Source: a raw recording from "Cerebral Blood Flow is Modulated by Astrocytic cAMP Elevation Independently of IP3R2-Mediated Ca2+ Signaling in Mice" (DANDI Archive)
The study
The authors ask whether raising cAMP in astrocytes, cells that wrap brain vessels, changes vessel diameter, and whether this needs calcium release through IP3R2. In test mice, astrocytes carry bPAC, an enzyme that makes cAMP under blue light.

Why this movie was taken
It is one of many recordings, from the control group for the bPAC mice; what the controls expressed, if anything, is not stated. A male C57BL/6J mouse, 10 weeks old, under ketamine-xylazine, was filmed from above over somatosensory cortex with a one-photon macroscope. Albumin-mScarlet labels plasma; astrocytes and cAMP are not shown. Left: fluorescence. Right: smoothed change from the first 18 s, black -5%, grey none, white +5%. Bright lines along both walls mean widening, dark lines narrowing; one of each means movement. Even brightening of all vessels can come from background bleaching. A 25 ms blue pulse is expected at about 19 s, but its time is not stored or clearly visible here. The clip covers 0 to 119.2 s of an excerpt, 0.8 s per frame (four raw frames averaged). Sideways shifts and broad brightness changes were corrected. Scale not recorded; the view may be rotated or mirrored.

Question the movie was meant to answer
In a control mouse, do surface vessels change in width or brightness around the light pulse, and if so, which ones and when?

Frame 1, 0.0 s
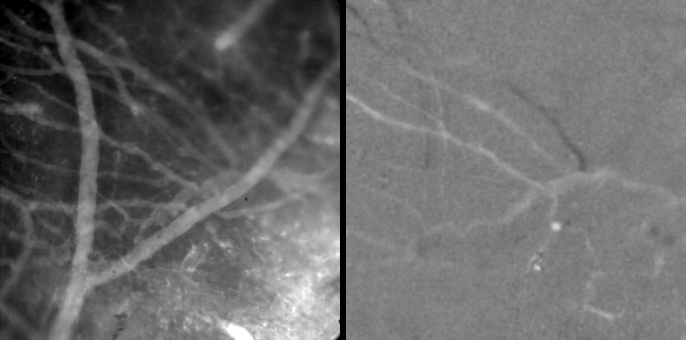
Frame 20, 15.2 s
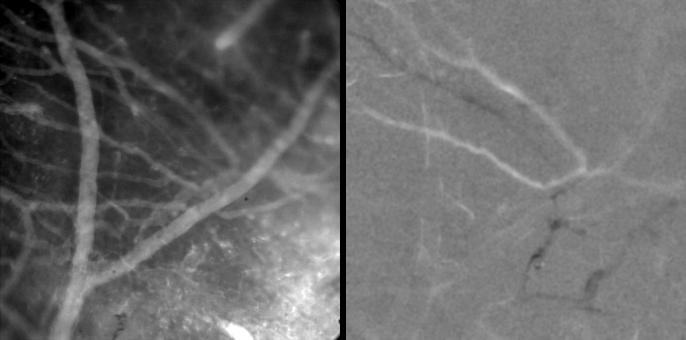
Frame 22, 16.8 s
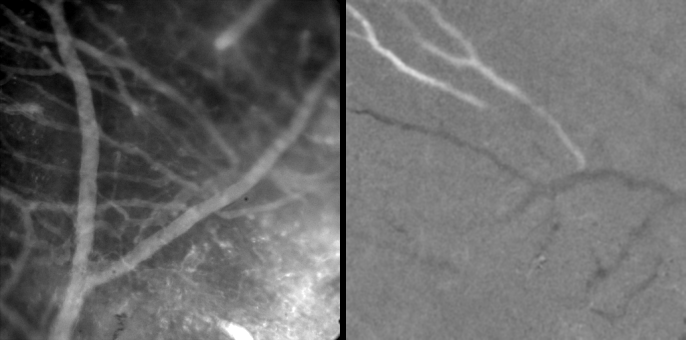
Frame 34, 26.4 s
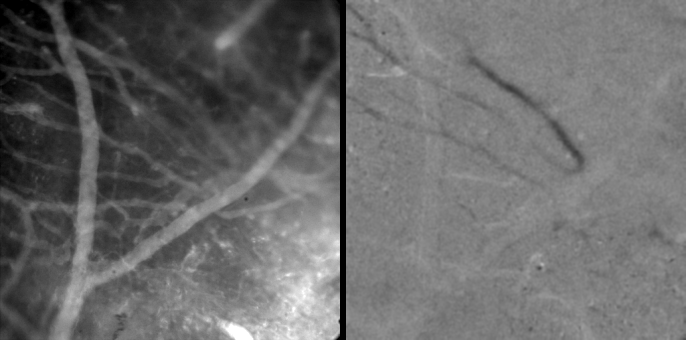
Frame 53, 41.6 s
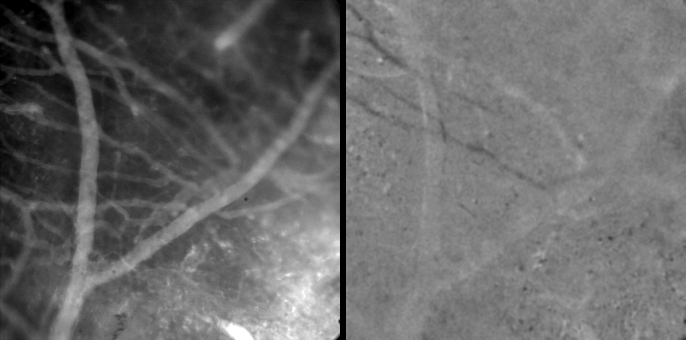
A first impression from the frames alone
The presumed venules cross large presumed veins without clearly draining into them, so the flow directions and arteriole/venule labels may be reversed. Seen: the lower and middle branches cross one broad trunk, meet, and their signal continues across or along the second trunk into a vessel on its far side (0.0, 20.0, 47.2, 95.2, 110.4 s). Established: surface arteries often cross veins, whereas a venule meeting a large vein usually drains into it. Inference: the crossings look arterial, but the apparent convergence looks venous. If the swings are aliased from a faster rhythm, apparent travel could be reversed in all branches together. The lower and middle branches would then diverge as arterioles, and the two-feeder branch would be a venule collecting from its limbs. Similar delays for slow and fast swings, as the notes argue, weigh against this but do not settle it.

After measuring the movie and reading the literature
Flickering brain vessels cross big veins without visibly joining
In one mouse, small flickering brain-surface vessels pass across two big vessels without visibly emptying into them, and the timing of the flicker in three of three branches argues against the flow having been read backwards, but which vessels are arteries or veins stays open.

The tests that would settle this (unaveraged frames, line scans, a wall dye) could not be run. What follows rests on one movie of one mouse, with supporting looks at five others.

Several thin vessels flicker across their whole width as their amount of glowing plasma changes. The first reader saw two of them cross broad trunks without joining, and asked whether all flow directions and artery/vein labels were backwards.

The crossing is real at both places measured: the signal continues beyond each trunk. The trunks hardly flicker, though one spot below a crossing reached r -0.48, and a small leak would be hidden. Among three other movies measured, one was clean, one left draining unresolved and one check failed.

The reversal is not supported. Averaging four frames can make a fast rhythm seem to travel backwards, but does not reverse how phase shift changes with frequency. In simulations with this timing that slope had the right sign in 360 of 360 runs. In the data it points from field edge to junction in lower and middle, and from tip to fork in upper: three of three branches, 0.64 to 1.00 s. Three findings weaken this: one upper path fits an aliased rhythm better, three of four intercepts are not zero, and lower's delays are uneven. The simulation also ignored dispersion. Order is seen; transport by blood is inferred, and conducted vasomotion remains possible.

The crossing may mean little. The view is a flat projection, so vessels in separate layers look as if they cross. In another mouse the trunks look sharper than the vessels crossing them, and pial and dural vessels lie together without connecting. Against this, part of the lower branch here is sharp too. Depth was not measured. Projection could equally make the junction look connected when it is not.

The labels stay open. Lower and middle carry different signals that together predict the vessel beyond the junction, as merging venules would. But their paired limbs at the field edge share a signal, as splitting arterioles would. Given lower and middle, upper moves oppositely to the vessel beyond the trunk (partial r -0.50). That could mean a shared arterial junction, but a deep vessel shows a similar negative link, as do two vessels in another field of this mouse, so a shared rhythm is as likely. Local background subtraction makes a processing halo unlikely. Excerpting should not create any of this.

The nearest paper opened (PMC10487464) uses the same label and thinned skull and names arterioles by shape and diameter dynamics. The source paper was not found. Nothing firm is left as new.

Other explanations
A. All directions reversed by aliasing (the reader's idea), about 0.07. For: the paired limbs of lower (r 0.62) and middle (0.75) share a signal, as if one parent split; limb A fits a fold better. Against: the upper limbs share theirs too (0.87); slopes and simulation.
B. Lower and middle are pial arterioles meeting, with upper and arc as outlets, about 0.15. For: crossing; negative upper-arc coupling. Against: the deep vessel is also negative with arc; upper poorly predicted by lower+middle (R2 0.26); arc direction unknown.
C. Lower and middle venules, upper an arteriole, as first labelled, about 0.5. For: two nearly independent inputs predict arc; one signal in two upper limbs. Against: paired limbs of lower and middle also share a signal; upper-arc coupling unexplained without a shared rhythm.
D. All venous, upper a second outlet, about 0.1; untested.
E. Delays are conducted vasomotion, about 0.15. Against: single-peaked lumen profiles; blur limits this.
F. Shared rhythm gives the upper-arc coupling, about 0.5. For: negative pairs exist elsewhere, deep-arc and two vessels in rec_16129988 (r -0.77). Against: similar sign in 5 of 5 bands. No test separates F from a shared junction.
G. Processing halo gives it, about 0.05: local background was subtracted (SD 1.5-2.4 against arc 7-15.6).
B, C and D compete; the remainder is undetermined. A, E, F and G are separate questions.

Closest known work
Nearest: PMC10487464 (opened at passages). Same: albumin-mScarlet, thinned skull, macroscope; dural vessels observable through the thinned skull; arterioles recognised by branching pattern, diameter and spontaneous diameter dynamics. Differs: no flow direction from lumen flicker in the passages read.
PMC6026131 (opened at passages): pial and dural vessels adjacent but unconnected; leptomeningeal anastomoses link pial arteries. Same: explains crossing without joining, and allows rival B. Differs: fixed, filled vessels, no flow.
PMC4332216 (opened at passages): flow in pial vessels through thinned skull; nothing decisive in the passages read.
PMC6750893 (abstract opening only): red cells at capillary bifurcations.
PMC1324794 not available.
Left as new: nothing firm; only the unexplained upper-arc coupling in one movie.

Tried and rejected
Best-lag correlation alone as a direction test: aliasing can shift or reverse its peak. Lags at 0.25-0.35 Hz: some land a cycle away. Shared signal between limbs as proof of a split: all three branches show it. Choosing fold models by fit quality: too close, and limb A favours the fold. Arc direction: undetermined. Deep slowness: at the search limit. Traces in rec_16129985 and rec_16129988: several jumped between vessels, so no directions claimed. One trunk spot in rec_16129977 with SD 13.7 probably lies on a flickering vessel. Not run: trunk null, focus measure, partial correlation for deep and arc, simulation with dispersion.

